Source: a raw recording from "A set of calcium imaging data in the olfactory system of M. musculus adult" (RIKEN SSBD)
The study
In vivo two-photon GCaMP imaging of the adult mouse olfactory system (sensory neuron cell bodies, their axon terminals in glomeruli, and mitral/tufted cells), comparing activity during nasal airflow and during odors at several dilutions.

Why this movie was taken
It is one of many recordings in that collection, not chosen for what it shows, and may be uneventful. A living, tracheotomized mouse expresses GCaMP3 in olfactory bulb mitral/tufted cells (dendrites in glomeruli, inferred). Odor: guaiacol 1:1000 (inferred from the file label) for 12 s, with artificial sniffing, one cycle per 0.6 s (inferred). Stimulus times were not recorded; onset near 55 s is inferred from other sampled trials of the series. Both panels show the same 445 x 24 µm strip, 0.66 µm per pixel. Top: fluorescence in gray. Bottom: dF/F against the mean of 48-53 s, blurred: black no change, red +30%, yellow +80%, white +150% or more, blue -25%, cyan -50%. 262 frames, 0.107 s apart, each the mean of 3 scans, cover 48.0-75.9 s of an 81 s recording. No motion or bleaching correction.

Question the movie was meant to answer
Does mitral/tufted cell fluorescence change around the odor exposure, where along the strip, when, and does it follow the sniff cycle?

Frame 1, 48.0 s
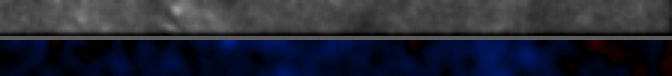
Mitral and tufted cells are the output neurons of the olfactory bulb. Each sends a primary dendrite into one glomerulus, where the axons of sensory neurons sharing one odorant receptor release glutamate onto its tuft. Periglomerular, short-axon and granule cells shape that drive through inhibition, so an odor can excite some glomerular channels and suppress others. GCaMP3 in the mitral/tufted cells reports calcium entering through synaptic receptors and voltage-gated channels, a slow and indirect readout of firing.

Because the mouse is tracheotomized, artificial sniffing sets nasal airflow independently of breathing. Airflow alone can drive bulbar neurons, as shown in other work, so the test is whether guaiacol adds to, suppresses or re-times that rhythm. With one sniff per 0.6 s, about five or six frames cover each cycle, though GCaMP3 kinetics will blunt the modulation.

The cells are now in their pre-odor state, about 7 s before the inferred onset. Resting fluorescence is diffuse, as expected of packed dendritic neuropil, with a few brighter streaks that are probably individual processes. Much of the strip sits slightly below its baseline mean, with only small patches above it. That could be a low point of sniff-driven activity, but one frame cannot separate this from noise or slight tissue movement.

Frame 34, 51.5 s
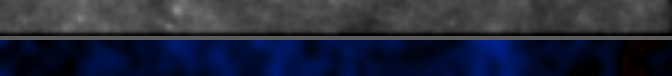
The mitral/tufted cells already follow the airflow before any odor: their calcium rises and falls once per sniff, every 0.60 s, with no sustained increase. Six full cycles pass, with peaks near 48.2, 48.8, 49.4, 50.0, 50.7 and 51.2 s and troughs between them; 48.0 and 51.5 s happen to fall in troughs. Air moving through the nose probably excites mechanosensitive or tonically active sensory neurons, whose volleys depolarize the tufts each cycle. In other work, airflow alone activates about half of glomeruli at the sensory input and more at mitral dendrites, to a degree that varies between glomeruli (PMC13116878).

The drive is patchy here too. It is strongest in two territories, the neuropil between the bright processes and the dark gap, and a patch farther beyond that gap, where calcium swings between about +10% and -10% of the mean. The opposite end, on the far side of the bright processes, swings about half as much. The neuropil just beyond the gap swings about a third as much, and that past the far patch barely moves. All move nearly in step, and their unequal gains argue against one strip-wide movement or brightness change.

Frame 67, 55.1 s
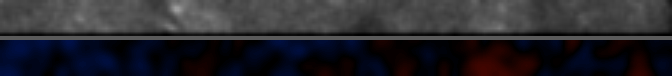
The mitral/tufted cells keep following airflow alone, and no odor response has begun by 55.1 s. Six more sniff-locked peaks pass, from 51.8 to 54.8 s, still 0.6 s apart and still confined mainly to the territory before the dark gap and the farther patch beyond it. Their size hardly changes, about +6 to +12% at peaks and -8 to -14% at troughs, so the drive per sniff and the resting level are steady.

At 55.1 s the farther patch is slightly above its mean, but it is coming down, from about +12% at 54.8 s to +4%, while the territory before the gap has fallen to about zero and the opposite end dips slightly below. This is the falling side of one more sniff swing, with the next trough due within about 0.1 s. The patch looks distinct because it has one of the largest airflow responses on the strip, not because guaiacol has reached it. The low reading there at 53.3 s was an ordinary sniff trough. This steady rhythm is the background against which odor can add, subtract or change the timing.

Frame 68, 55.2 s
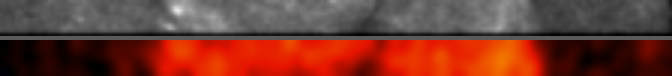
Mitral/tufted dendrites in three neighboring glomerular territories, one before the dark gap and two beyond it, have fired up together. Within one 0.1 s frame their calcium signal jumps from near baseline to about 30-45% above it, several times any airflow swing. The jump comes when the airflow rhythm alone should be reaching its trough, so a new input has arrived. The timing fits the first effective guaiacol sniff: sensory axons probably release glutamate in a synchronized volley, and the tufts depolarize and admit calcium about as fast as GCaMP3 can report.

The farther territory beyond the gap is highest, near +45%, but it shows no lead over its neighbors. The nearer one, which had almost ignored airflow, rises as fast as the others, so odor sensitivity and airflow sensitivity are separate properties of these glomeruli.

The active zone stops abruptly near the bright processes and again at the far border, while the flanking neuropil only returns to slightly above baseline. Such sharp limits, with resting structures in place, suit glomerular borders and argue against strip-wide brightening or movement.

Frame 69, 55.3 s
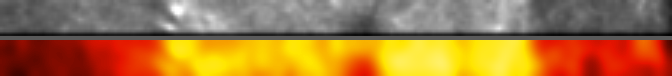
Mitral/tufted dendrites in the three leading territories are still loading calcium: within about 0.1 s their signal roughly doubles, to about 75-100% above baseline and highest beyond the dark gap. GCaMP3 lags calcium, so this steep climb probably reflects one continuing volley of sensory input and dendritic spiking rather than a second event.

The flanking neuropil now joins, one frame later and more weakly. Beyond the sharp far border it jumps from near baseline to about 30%, with a stronger patch near the strip's end; on the opposite side the rise, averaging about 20%, fades with distance from the bright processes. The separate patch suggests glomeruli with weaker or later guaiacol drive, whereas the fading side could be partly out-of-focus light from the active zone. The sharp limits therefore mark differences in strength and timing, not responding versus silent tissue. These unequal gains still argue against a uniform brightness artifact. This rise also overlaps the phase at which airflow alone would lift calcium, so part of it may be the ordinary airflow volley, though that was only about a tenth of this size.

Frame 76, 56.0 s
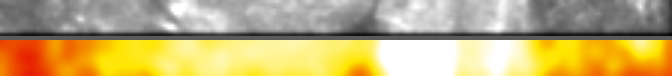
The mitral/tufted dendrites now carry the sniff rhythm on top of the odor rise, at several times its airflow-only size. In the leading territories calcium peaks at about 55.4-55.5 s, sags at 55.6-55.7 s, then climbs again from 55.8 s to a second peak at 55.9-56.0 s. A second odor-laden sniff has therefore probably brought a new sensory volley. The sag never nears baseline and the second peak exceeds the first: about +120% against +97% before the gap, +140% against +127% in the farther territory, and past +150% in the nearer one. Residual calcium and slow GCaMP3 decay probably let the volleys sum, perhaps as odor concentration builds.

The nearer territory beyond the gap, which hardly followed airflow, is now the most strongly driven: it is the core of the guaiacol response.

The end on the far side of the bright processes lags. Before odor it swung in step with the others; now it is still near its trough at 55.8 s while the leaders rise, and still climbing at 56.0 s when they peak. This delay weakens the idea of out-of-focus light, which would rise simultaneously, and favors weaker or later input there.

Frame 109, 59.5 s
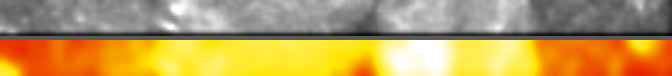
Guaiacol keeps driving the mitral/tufted cells once per sniff, and it has also changed when in the sniff they fire. Six more cycles pass, with calcium swinging about 40-50 percentage points in the leading territories. Relative to the airflow rhythm before odor, the swing now comes about 80 ms earlier before the gap and 55 ms earlier in the farther territory, but about 80 ms later at the opposite end. Neighbors that moved in step are now spread in phase. GCaMP3 kinetics blur the absolute times, but shifts in opposite directions probably reflect earlier and later synaptic drive, a timing code on top of amplitude.

The leaders are also weakening slowly. Sniff peaks fall from about +120% to +95% before the gap and from +140% to +110% in the farther territory; the core leaves the top of the scale after about 57.8 s and peaks near +145% by 59.5 s. Neuropil past the sharp border falls from about 70% to 50%. Sensory adaptation probably contributes, as shown for longer odor exposures in other work (PMC4585128), along with presynaptic and granule-cell inhibition; a falling odor supply would look similar. The opposite end does not weaken, still peaking near 60-70%, and a small patch at its tip strengthens.

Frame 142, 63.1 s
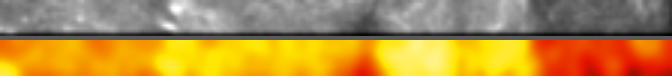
The leading mitral/tufted territories keep losing response strength sniff by sniff while the inferred odor is still on, yet each cycle still re-excites them. From 60.2 s to 63.1 s the core's peaks step down from about +145% to near +125%, those before the gap from 90% to 75%, those of the farther territory from 110% to 95%, and those past the sharp border from about 45% to 40%. The swings themselves stay about 40-50 points, so every volley still arrives; what sinks is the level on which it rides. Continuing receptor adaptation and inhibition suit this, although a falling odor supply remains possible.

The opposite end behaves differently. Its cycle average wavers near 55-63% until 62.6 s, then steps up, peaking near 70% at 62.9 s and staying above 60% in the next trough. Its rhythm has also slipped later, so that its 62.9 s peak falls on the leaders' trough. This is therefore both a real gain and a phase difference. Slowly building input could explain it: in other work, glutamate drive onto some glomeruli grows over successive sniffs of odor (PMC8059884).

The small patch at that tip holds its level, whereas its counterpart past the sharp border fades with the tissue around it.

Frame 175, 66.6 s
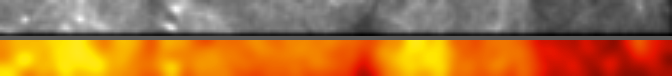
The mitral/tufted territories settle into two opposed patterns: the early leaders slide slowly while the opposite end, beyond the bright processes, holds its raised level. Sniff peaks fall only from about 123% to 115% in the core, from 95% to 85% in the farther territory, from 75% to about 70-75% before the gap, and from 40% to 36% past the sharp border. Their troughs sink a little more, so the tufts now clear more of their calcium between volleys. The low values at 66.5-66.6 s are such a trough and the upstroke out of it, not a loss of response.

The opposite end averages about 65-70% throughout, with peaks of 75-85% around small bright processes that brighten in place. It now swings roughly against the leaders, peaking in their troughs, about 150 ms later than it did under airflow alone. Slowly built guaiacol drive, or release from inhibition when the leaders fall silent within each cycle, could explain a late, steady input.

Opposite behavior in neighbors argues against uniform bleaching, and similar swings recur every 0.6 s, so tissue drift is an unlikely cause.

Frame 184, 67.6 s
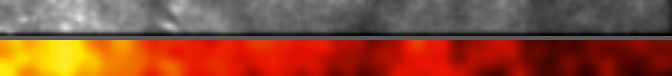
The leading mitral/tufted territories fire their last full odor volley, then lose their drive. At 66.7-66.8 s they peak normally, near +75% before the gap, +85% in the farther territory and +110% in the core, and fall to a normal trough at 67.1 s. The next upstroke comes on time but fails: the territory before the gap reaches only about 50% at 67.3 s, the farther one merely pauses near 30%, and the core keeps falling, to about 30% by 67.6 s.

Because the small rebound before the gap keeps the 0.6 s beat, the sniffing has not stopped; what is missing is the odor. The core has been strongly active for about 12 s, matching the stated exposure, so guaiacol has probably left the airflow between these two sniffs. Neuropil past the sharp border falls to about 10%.

The opposite end peaks later, at 67.0 s, near 85% overall and almost 100% around its small processes, and still holds about 70%. Persistent firing, slowly clearing odor at its receptors or release from inhibition could sustain it.

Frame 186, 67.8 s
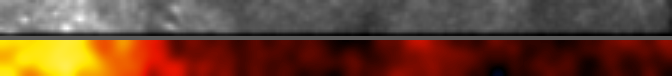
The mitral/tufted dendrites of the leading territories have now lost nearly all their odor-evoked calcium, while those at the opposite end gain slightly. From 67.6 to 67.8 s the territory before the dark gap falls from about 30% to 11%, the core from 29% to 16%, and the farther territory from 20% to 6%. Two processes coincide here: guaiacol drive has gone, and a sniff trough is due about 0.6 s after the one at 67.1 s. The fast drop before the gap is therefore partly the ordinary end of a sniff volley. None of these territories falls below its pre-odor mean, so suppression below rest is not shown; one tiny spot below baseline is too brief to establish it.

At the opposite end calcium rises from about 69% to 75% and then holds, reaching 84% around its small processes, which brighten in place. This is its next sniff-phase rise after the peak at 67.0 s, so these cells still follow airflow and still peak in the others' trough. Residual odor, persistent firing or disinhibition could sustain them. The sharp divide beside the bright processes argues against a uniform fluorescence loss.

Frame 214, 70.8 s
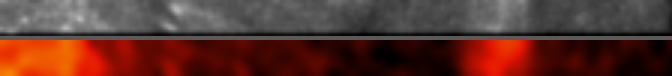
Once odor is gone, mitral/tufted dendrites in two territories resume a strong rhythm with the sniff, so this is re-excitation by each breath of air rather than one delayed event. The farther territory beyond the dark gap peaks at about 50% at 68.1 s, 63% at 68.6 s and 70% at 69.3 s, then repeats that height every 0.6 s, with troughs near 25-35%. The territory before the gap swings with it, between about 5-10% and 30-36%. The low reading at 70.8 s is one more trough.

These are the same two territories that followed airflow most strongly before odor, but the swings are now about one and a half times as large before the gap and twice as large in the farther one. The neuropil between them, the core of the guaiacol response, decays to about 10% and barely swings. Lingering guaiacol should favor that core, so raised gain for airflow input fits better, perhaps through release from inhibition built up during odor or lasting excitability; a farther territory much more sensitive to trace odor remains possible. The quiet core also makes tissue movement an unlikely source.

The opposite end decays slowly, from about 70% to 35%, as its small processes dim.

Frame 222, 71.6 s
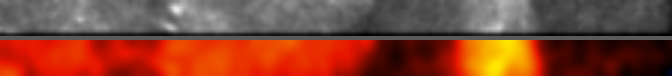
The post-odor mitral/tufted rhythm continues unchanged, one calcium rise per 0.6 s of airflow. The farther territory beyond the dark gap rises from about 30% at 70.8 s to nearly 70% at 71.0-71.1 s, sags to about 35% at 71.4 s, then climbs back to 70% at 71.6 s. The territory before the gap swings with it, from near 10% to 33%, back to 10%, then to 37%. Equal peaks in successive cycles show that each volley is renewed with little change, so the raised airflow gain is not yet fading.

The opposite end runs almost out of phase, near 40% in the others' trough at 71.4 s and about 25-30% at their peaks, perhaps through later sensory input or lateral inhibition. The former guaiacol core, between the two rhythmic territories, stays at 10% or below, so the drive is selective. Release from inhibition or lasting excitability still fits; lingering guaiacol fits less well, because the tissue it drove hardest is silent. That quiet neighbor also leaves little room for breathing-linked tissue tilt, which should move all three together.

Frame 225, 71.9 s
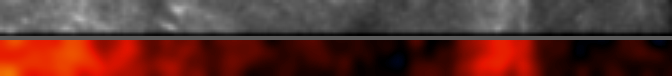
Mitral/tufted dendrites in the two rhythmic territories drop into another post-odor trough, about 0.6 s after the last one, keeping their lock to the sniff cycle. Calcium probably clears as the sensory volley ends and inhibition follows it. The territory before the dark gap eases at first, then falls steeply, from 37% to 8% in 0.3 s. The one beyond the gap declines more steadily, from about 70% to 28%. That residue suggests stronger drive there, with calcium or GCaMP3 signal carrying over between sniffs.

The fall before the gap starts slightly ahead of the fall beyond it, so the two glomerular territories are not perfectly in step as they were before odor; the one before the gap keeps some of the earlier timing it took on with guaiacol.

The opposite end stays active, edging from about 29% to 33%, so its offset phase persists for another cycle. Later sensory input or lateral inhibition could produce this. The bright processes dim with the territory they border, while the former guaiacol core beside these swings stays near baseline, so tissue tilt can add little.

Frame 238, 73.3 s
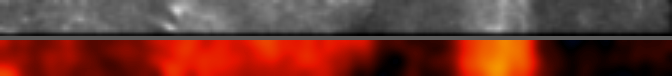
The mitral/tufted dendrites of the two rhythmic territories keep answering each sniff about 5-6 s after the inferred odor end. Beyond the dark gap calcium climbs to about 70% at 72.3 s, falls to 30% at 72.6 s, returns to about 64% at 72.8 s, dips again at 73.1 s and is back above 50% and rising. The territory before the gap swings in step, between about 5-10% and 30-35%. These swings exceed those before odor in the same two territories, so airflow drives them with a raised gain.

Their timing says more about the cause. In the farther territory the swing has returned to the phase of the sniff it held before odor, having come about 55 ms earlier during guaiacol; before the gap, most of the 80 ms advance is also undone. Odor still present should have kept the earlier phase, so heightened response to plain airflow fits better than lingering guaiacol.

The opposite end peaks near 38% at 72.5 s, then falls to 16% by 73.3 s, its lowest since odor onset, suggesting that its prolonged drive is running down. Small sub-baseline spots recur beside the gap at troughs, too brief and small to establish inhibition.

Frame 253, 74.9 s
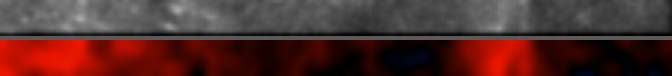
The mitral/tufted dendrites of the two rhythmic territories still answer each sniff some 7-8 s after the inferred odor end, with a response that has begun to wane. Beyond the dark gap calcium peaks near 64% at 73.4 s, then at about 56-59% at 74.1 and 74.6 s, and falls to about 25% in the troughs at 73.8, 74.4 and 74.9 s. Both peaks and troughs are lower than near 72 s, as expected if post-odor excitability fades or a trace of guaiacol clears. The territory before the gap moves in step, between about 6% and 32%, with little decline.

The opposite end keeps its offset phase, rising to about 22-26% when the others fall and dropping below 20% at their peaks. Its earlier decline has lasted: in the same phase it reached about 40% until 72.5 s, so its prolonged drive has fallen by more than a third.

The former guaiacol core, between the rhythmic territories, is back at its pre-odor level, touching zero at troughs, most broadly at 74.9 s. With values so close to baseline, neither suppression nor bleaching is needed.

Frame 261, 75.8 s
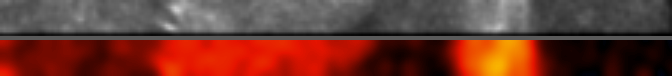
The mitral/tufted dendrites of the two rhythmic territories go through another full sniff cycle and start the next, still re-excited roughly 8-9 s after the inferred odor end. Beyond the dark gap calcium climbs from about 25% at 74.9 s to 55% by 75.3 s, sags to 22% at 75.6 s, then returns to about 56% at 75.8 s. The territory before the gap keeps step, from about 6% to 26%, down to 4% and back to 29%. These peaks and troughs match those since about 74 s, so after its earlier decline the response has leveled off, still with about twice the airflow swing seen before odor in the farther territory. Lasting excitability fits this plateau; a slowly clearing odor should keep declining.

The opposite end drifts down from about 23% to 12%, with no rebound in the others' 75.6 s trough, unlike in the previous cycles, so its offset drive is probably failing. The former guaiacol core between the rhythmic territories stays within a few percent of baseline throughout, showing that calcium there has fully recovered while its neighbors' responses have not.

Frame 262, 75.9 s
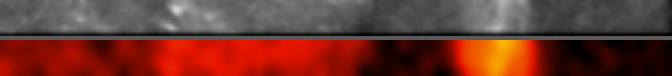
The mitral/tufted dendrites of the two rhythmic territories are holding at the top of a sniff-driven calcium rise, with no further upstroke. Beyond the dark gap calcium stays near 55%, and before the gap it eases marginally from about 30%. The sensory volley has probably ended its steep phase, with calcium entry and clearance briefly in balance before the next trough.

The opposite end edges up from about 13% to 17%. That suits its later phase and leaves the failing drive proposed at 75.8 s unproven, but so small a step is close to frame-to-frame flicker.

The movie therefore ends with these cells still re-excited by sniffs about 9 s after the inferred odor end, while the former guaiacol core between them and the neuropil beyond the far one stay near baseline. The pattern matches the airflow map seen before odor, at higher gain, which favors lasting excitability over lingering guaiacol. Without recorded odor times or a measure of odor at the nose this is not settled, and full recovery is not seen.

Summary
Mitral/tufted cells receive odor input from sensory axons in glomeruli, where local interneurons shape it. Before odor, airflow alone already drove their calcium once per 0.60 s sniff, in step along the strip. The swings, about 20 percentage points, were largest in the territory before the dark gap and the farther territory beyond it. At 55.2-55.3 s, three territories from the bright processes to the sharp far border rose together to about +75-100%, and the flanks followed more weakly. The nearer territory beyond the gap, almost blind to airflow, became the core of the guaiacol response, above +150%. The sniff rhythm continued on top, in shifted phase, while the leaders weakened slowly, consistent with adaptation and inhibition, and the opposite end rose late, to about +85% at 67.0 s. The odor drive failed between 66.8 and 67.4 s, about 12 s after onset. From 67.9 s the two airflow-driven territories swung again with each sniff, at about twice (farther) and one and a half times (before the gap) their pre-odor size, and still did at 75.9 s, while the core stayed near baseline. Raised gain for airflow input fits this best.

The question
The movie answers the question well for one strip. Fluorescence changes around the inferred exposure: onset at 55.2 s, strongest between the bright processes and the sharp far border, loss at 67.4-67.8 s, and a slower rise and decay at the opposite end. It follows the sniff cycle before, during and after odor. Guaiacol also shifts the phase: about 80 ms earlier before the gap and 55 ms earlier in the farther territory, but 80-150 ms later at the opposite end. The three other guaiacol trials of this field repeat the map, the 12 s duration, the phase shifts during odor and the post-odor rhythm. Neither odor nor sniff times were recorded, so odor cause and absolute phase remain inferred. The nearly still core beside strongly swinging neighbors after odor makes tissue tilt a minor factor.

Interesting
1. After odor, rhythm returns only where airflow drove strong swings before it, at higher gain, and the most guaiacol-driven territory is silent (69.3, 71.1, 75.8 s). In the farther territory its phase is back to the pre-odor value. I am confident of the pattern. That it reflects lasting excitability or release from inhibition, not residual odor, is likely but untested. Odor measurement at the nose, sensory-terminal imaging, stopping the airflow after odor and local GABA receptor block would separate these.

2. Under airflow the territories move in step; under guaiacol they spread in phase, in both directions. This could be a timing code for odor identity carried on an airflow rhythm. Confidence in the relative shifts is high, because they recur in four trials, though GCaMP3 blurs absolute times. Recorded airflow, a faster indicator and other odors would test it.

3. The opposite end gains calcium as the leaders weaken, comes to peak in their troughs, and is still near +70% at 67.6 s when they have fallen to 20-30%. It may have slowly building, slowly clearing input, as seen for glutamate drive in some glomeruli (PMC8059884), or be released from lateral inhibition. The pattern is clear, but the mechanism is a guess. Glutamate imaging there, and silencing the leading glomeruli optogenetically, would test it.

